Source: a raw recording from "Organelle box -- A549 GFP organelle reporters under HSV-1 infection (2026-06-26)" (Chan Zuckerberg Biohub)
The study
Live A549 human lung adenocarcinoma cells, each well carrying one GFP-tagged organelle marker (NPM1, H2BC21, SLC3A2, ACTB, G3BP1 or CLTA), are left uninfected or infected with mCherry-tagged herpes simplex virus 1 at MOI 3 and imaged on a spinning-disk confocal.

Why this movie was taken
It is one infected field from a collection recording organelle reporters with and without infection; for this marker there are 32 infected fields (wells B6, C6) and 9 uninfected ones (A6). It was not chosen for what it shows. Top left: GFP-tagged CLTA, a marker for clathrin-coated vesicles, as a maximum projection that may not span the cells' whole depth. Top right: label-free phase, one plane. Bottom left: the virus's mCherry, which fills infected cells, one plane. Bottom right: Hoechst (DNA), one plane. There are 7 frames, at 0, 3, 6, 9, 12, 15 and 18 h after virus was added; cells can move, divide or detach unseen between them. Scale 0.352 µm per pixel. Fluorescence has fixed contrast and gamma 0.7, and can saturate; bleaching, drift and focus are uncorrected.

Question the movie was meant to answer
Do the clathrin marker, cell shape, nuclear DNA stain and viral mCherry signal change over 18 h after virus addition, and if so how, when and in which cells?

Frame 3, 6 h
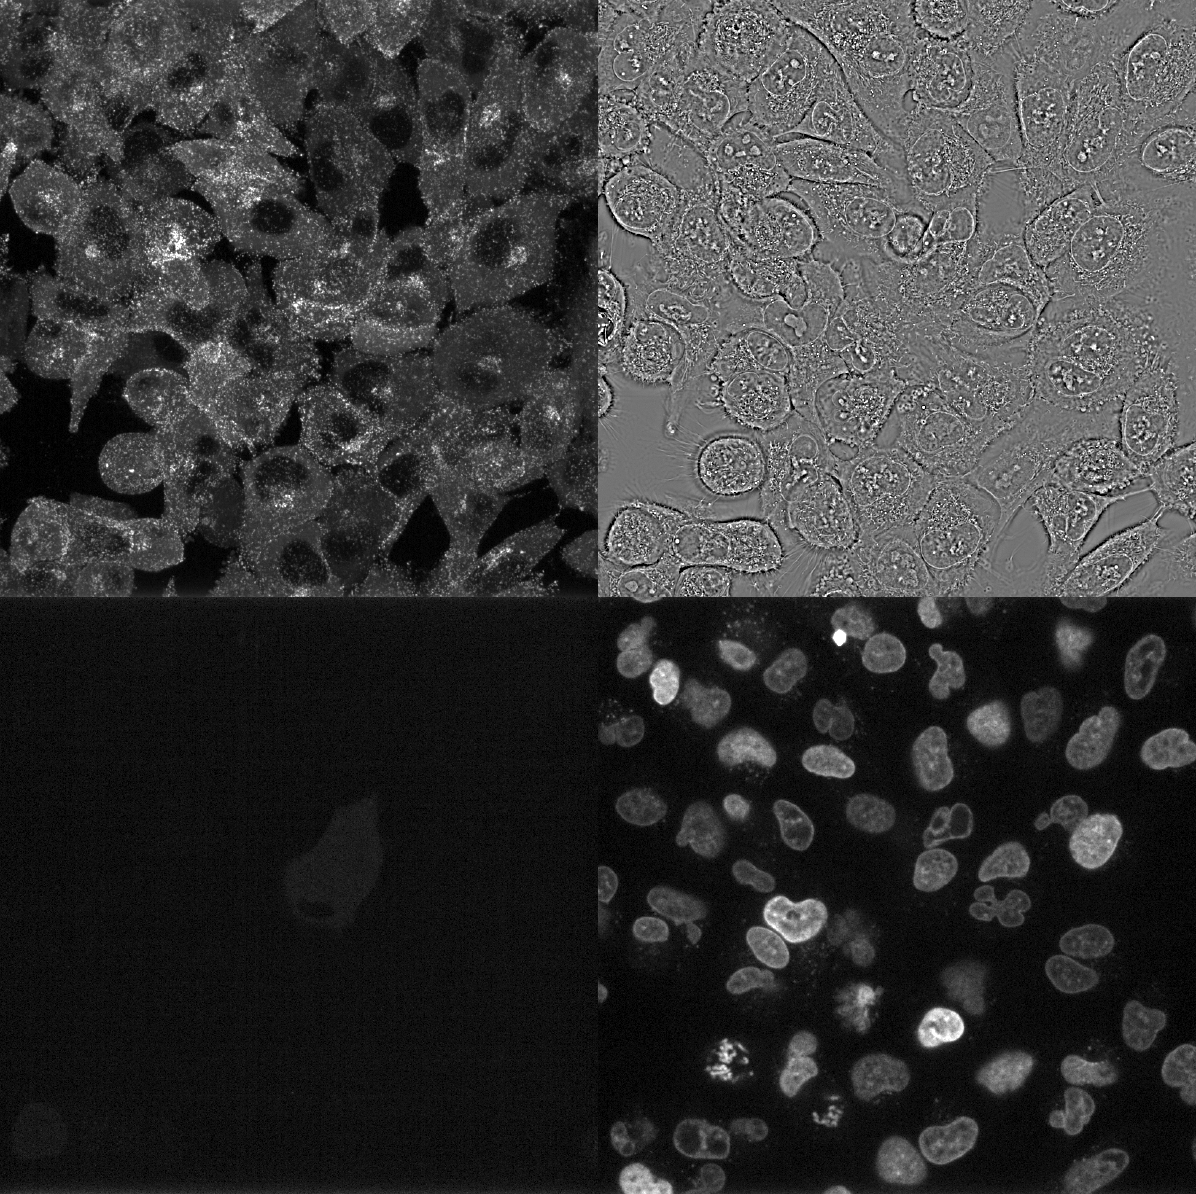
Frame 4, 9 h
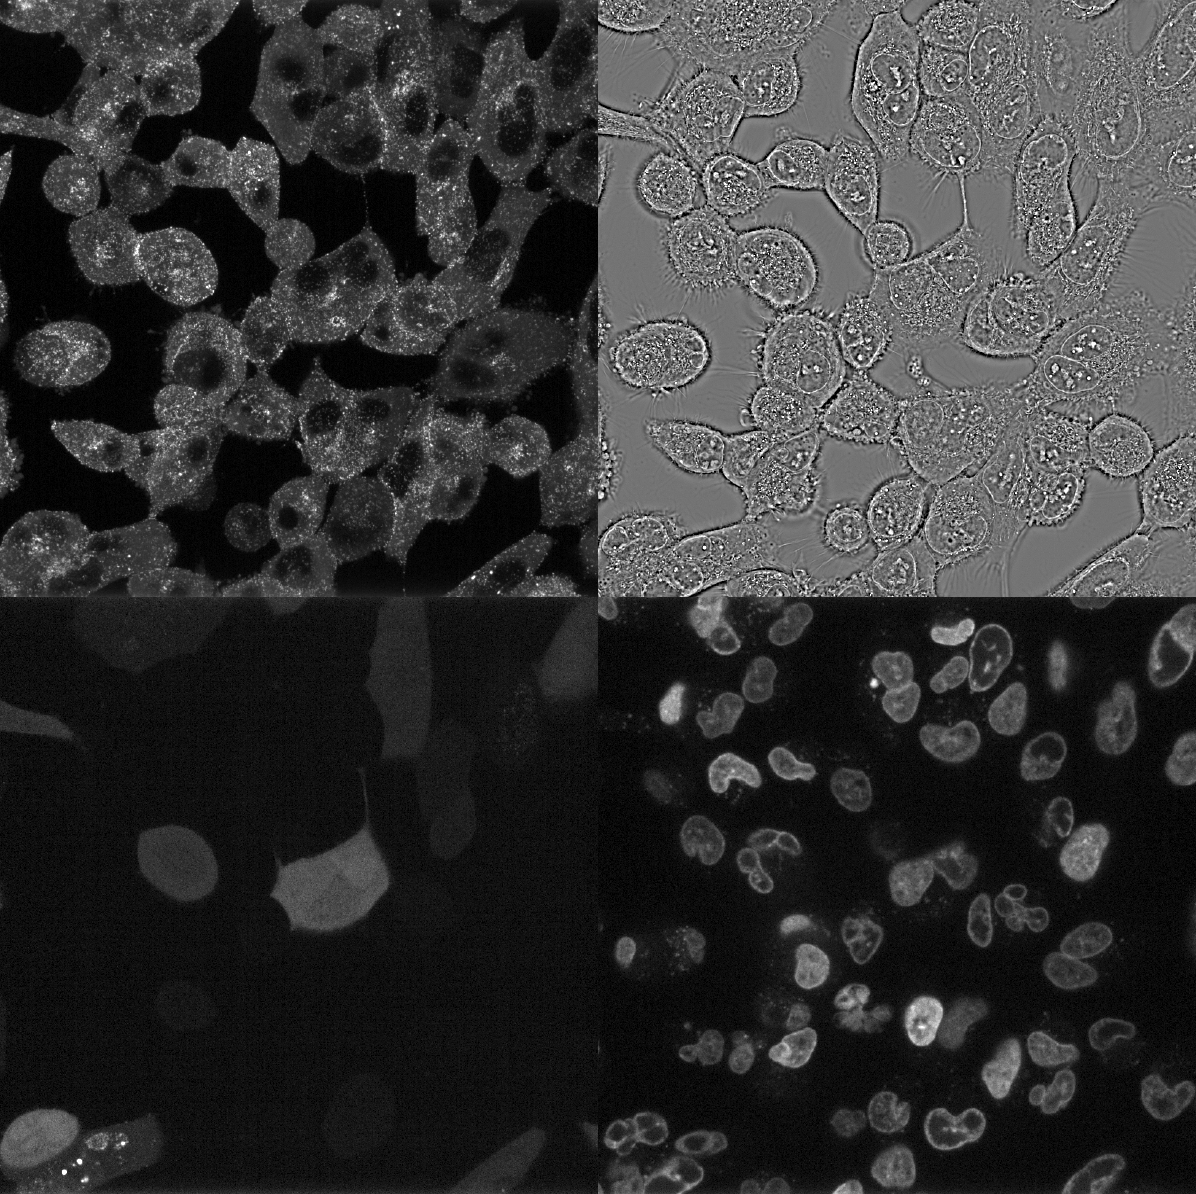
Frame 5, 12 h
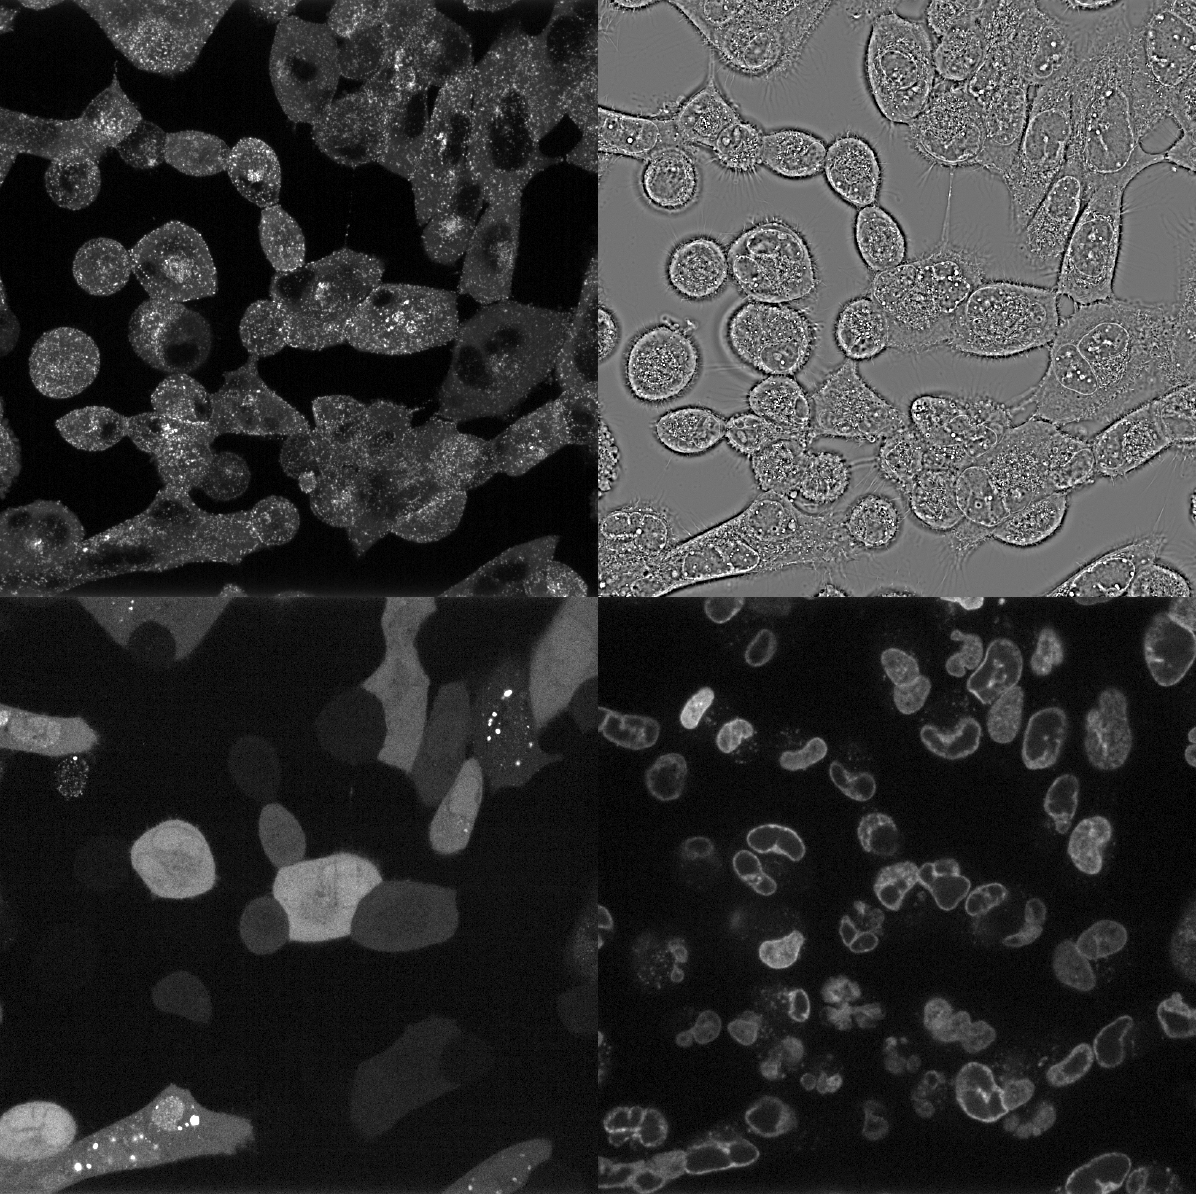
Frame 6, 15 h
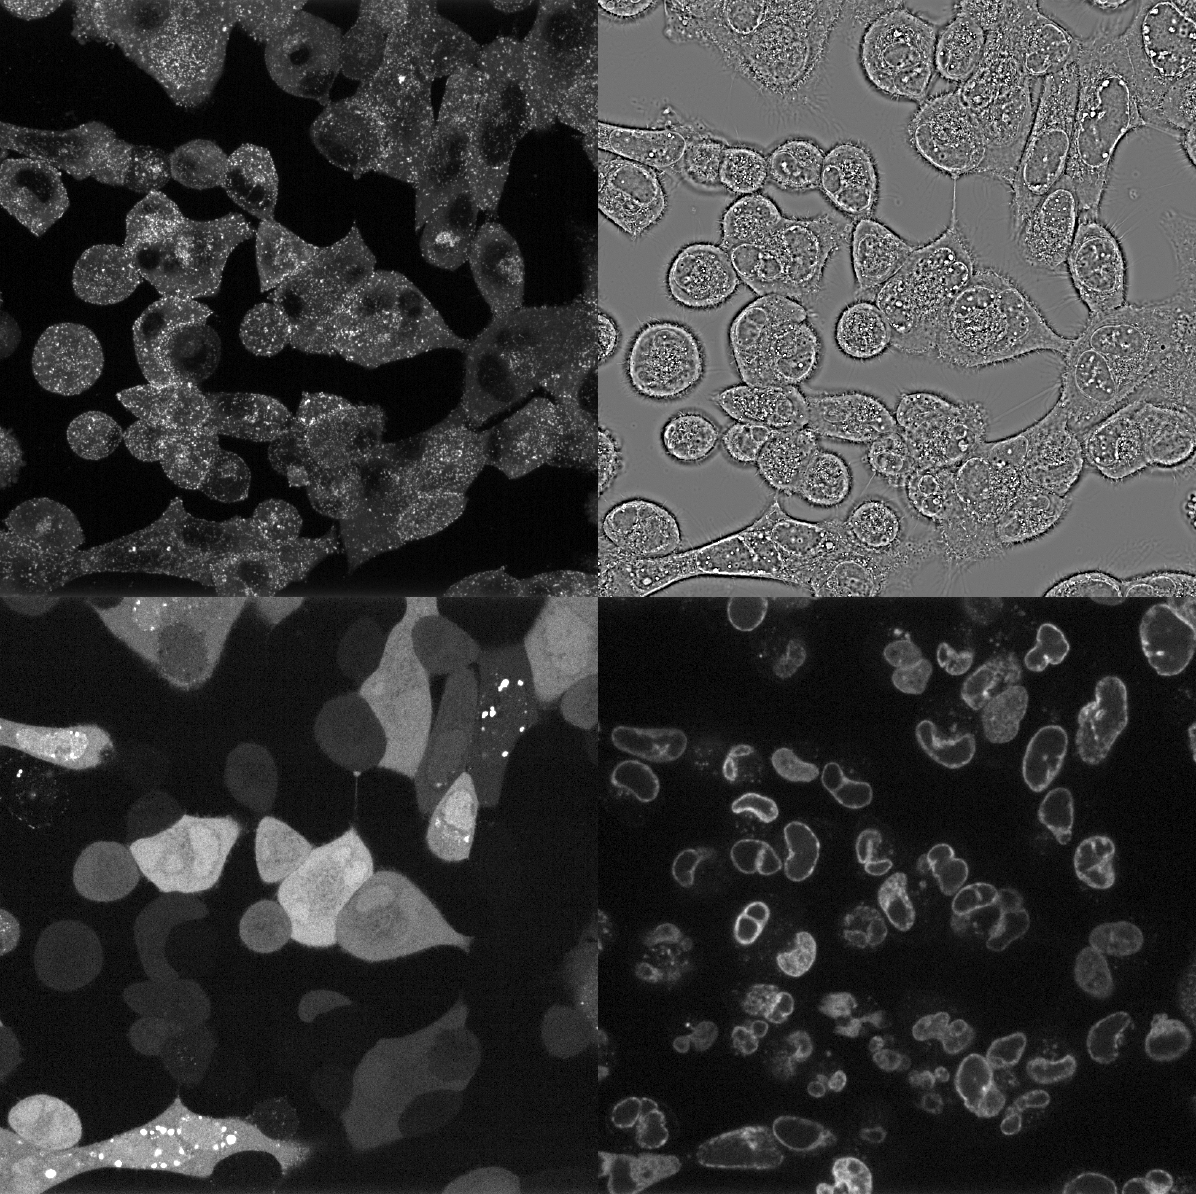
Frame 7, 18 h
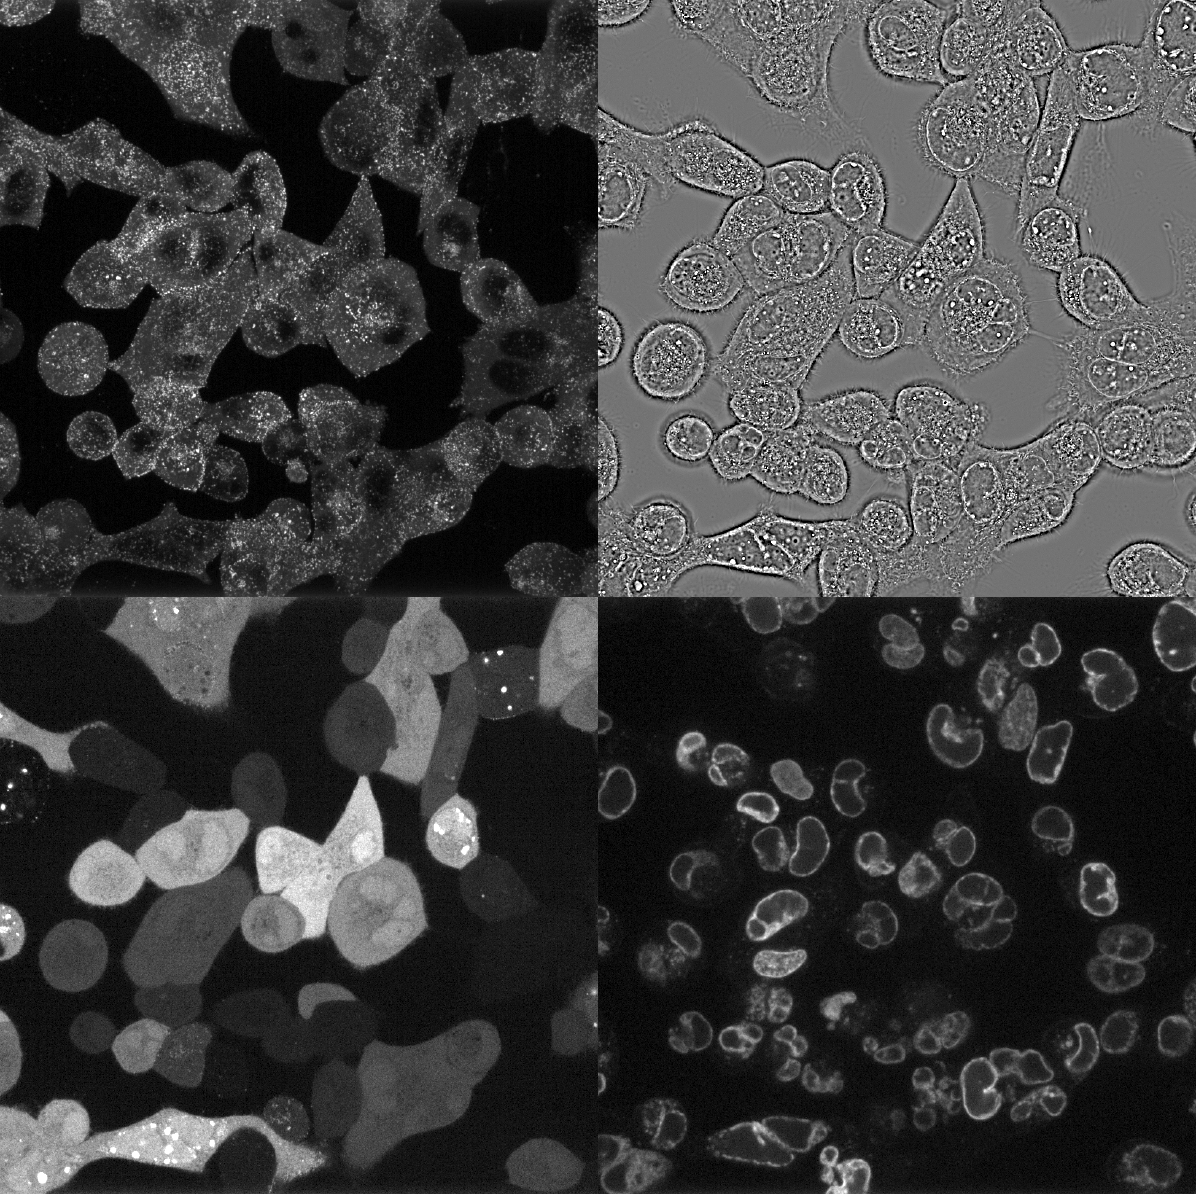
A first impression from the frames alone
Two cells that differed in both mCherry and CLTA become one evenly filled cell with two nuclei. Frames: a mCherry-positive crescent borders a darker, CLTA-poor cell at 15 h; at 18 h one broad, uniform profile holds two nuclei. Known: HSV-1 glycoproteins can drive cell fusion, and cytosolic contents mix quickly after fusion. Inference: two independent markers evening out favours fusion over coincidental late expression. Fusion in only a few contacts would be notable, since wild-type strains usually fuse cells little.

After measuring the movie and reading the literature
Herpes-infected lung cell appears to merge with neighbour
In one of 14 neighbouring cell pairs examined, a glowing herpes-infected lung cell and its dark neighbour, clearly separate at 15 hours, had become one evenly filled outline with two nuclei at 18 hours, most simply explained by cell fusion, a known herpes effect, though no membrane label was available to prove it.

Herpes simplex virus carries fusion machinery, and some strains merge infected cells. Did one pair here merge between 15 and 18 h? What could not be tested comes first: no membrane dye, z-stack or intermediate time, and no fusion-deficient virus. Open cytoplasm and viral cause are therefore inferred.

At 15 h a mCherry-positive, CLTA-rich crescent hugs a cell that is nearly mCherry-negative and CLTA-poor, with 8-fold and 4-fold steps. A CLTA-poor cell, apparently the same one, is visible from 0 h. At 18 h there is one outline with two nuclei. mCherry differs by about 1-2% between the halves; the largest remaining split is 1.09 in mCherry and 1.25 in CLTA, and stays so when a threshold that could have faked evenness is removed. The dark cell's evenly stained nucleus persists with similar area and texture.

Of 14 uneven contacts followed by hand, this is the only one that lost its step in both markers and its visible edge: 1 of 14. The observation is confirmed, and fusion is the best reading for this pair.

Several measurements weaken the wider claim. Four other contacts came within 1.25-fold in mCherry, at least two while keeping a visible border or separate outlines, so late expression can even out brightness. One of the four loses its mCherry edge but not its CLTA difference. Evenly stained nuclei occur in 8 of 34 mCherry-positive nuclei here and 19 of 134 in four infected fields at 18 h, so nuclear texture is supporting evidence only. Summed mCherry rose 4.4-fold and summed CLTA 1.4-fold, so conservation by mixing was not shown. An automatic contact count failed its positive control and is not used.

Projection could blend CLTA from stacked cells, but mCherry is one plane and is even as well. Engulfment should leave a dark hole round the inner nucleus and does not.

No other infected movie shows a complete repeat. In well B6 one lobe nearly evens but keeps an outline; two others hold multinucleate profiles by eye. Uninfected fields have no mCherry and contain multinucleate cells, so they are no strict negative control.

The record names no strain and has no paper. The nearest paper opened, PMC5962101, reports that HSV-1 rarely fuses cells unless it carries syncytial changes or salubrinal is added. What is left is one live A549 example, a new case of a known kind. A membrane dye and imaging every few minutes would settle it.

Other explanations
1. Independent late mCherry expression, about 8%. For: near-evening without border loss occurs at other contacts (6 and 9); another cell rose 13-fold in 3 h. Against: CLTA also evened and the border vanished in this pair only.
2. Overlap, engulfment or focal shift, about 8%. For: a crescent round a cell resembles engulfment; mCherry and Hoechst are single planes; CLTA is a maximum projection, which can blend stacked cells and hide a boundary. Against: one-plane mCherry is itself even, with no dark hole round the in-focus nucleus, and phase shows one outline.
3. Dark cell left and another nucleus arrived, about 1%. Against: area, brightness and texture match.
4. Sister cells with a reopened bridge, under 1%. Against: CLTA levels and nuclear states differed.
5. Display, averaging or excerpt artefact, under 1%. Projection could produce the CLTA evening but not the one-plane mCherry evening; the threshold bias was removed.

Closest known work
Nearest opened: PMC5962101 (passages). HSV-1 with gB, gK, UL20 or UL24 syncytial changes fuses cells; fusion rarely occurs in HSV-1 infections otherwise, unless salubrinal is added; the gB variant prefers uninfected neighbours. Same: fusion of infected cells by 12-18 h. Differs: Vero, fixed cells, no single pair followed. Left as new: one A549 pair followed before and after with a host and a viral marker.
PMC10675736 (opened, passages): isolate HB94 makes many syncytia, HN19 only a small portion of membrane fusion. Differs: Vero, fixed, 24 h.
PMC12499918 (opened, passages): syncytial glycoprotein variants evolve in Vero culture. Differs: plaque and evolution study.
PMC13556964 (opened, passages): review stating infected cells fuse with adjacent uninfected tumour cells. Differs: syncytial oncolytic strains.
PMC5378911 and PMC6832731 (abstracts only): chromatin margination in HSV-1 infection.
PMC9230972 and PMC6689178 (abstracts only): circulating strains; fusion-enhanced oncolytic HSV-1.

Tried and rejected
First mask leaked into neighbours, replaced by hand outlines; those were then re-run without the mCherry threshold. Automatic contact segmentation failed its own positive control, merging the crescent and the dark cell at 15 h, so its counts are not used. A check's points for the dark cell at 15 and 18 h were misplaced and dropped. Summed-signal conservation came out against simple mixing. Contact 3 keeps a faint ring and uneven CLTA; contacts 6 and 9 even out but keep a border or separate outlines; none is counted as fusion. The bright three-lobed cell was not counted: mCherry was already similar at 15 h and a phase line persists. Nuclear evenness was weakened as evidence by a check.

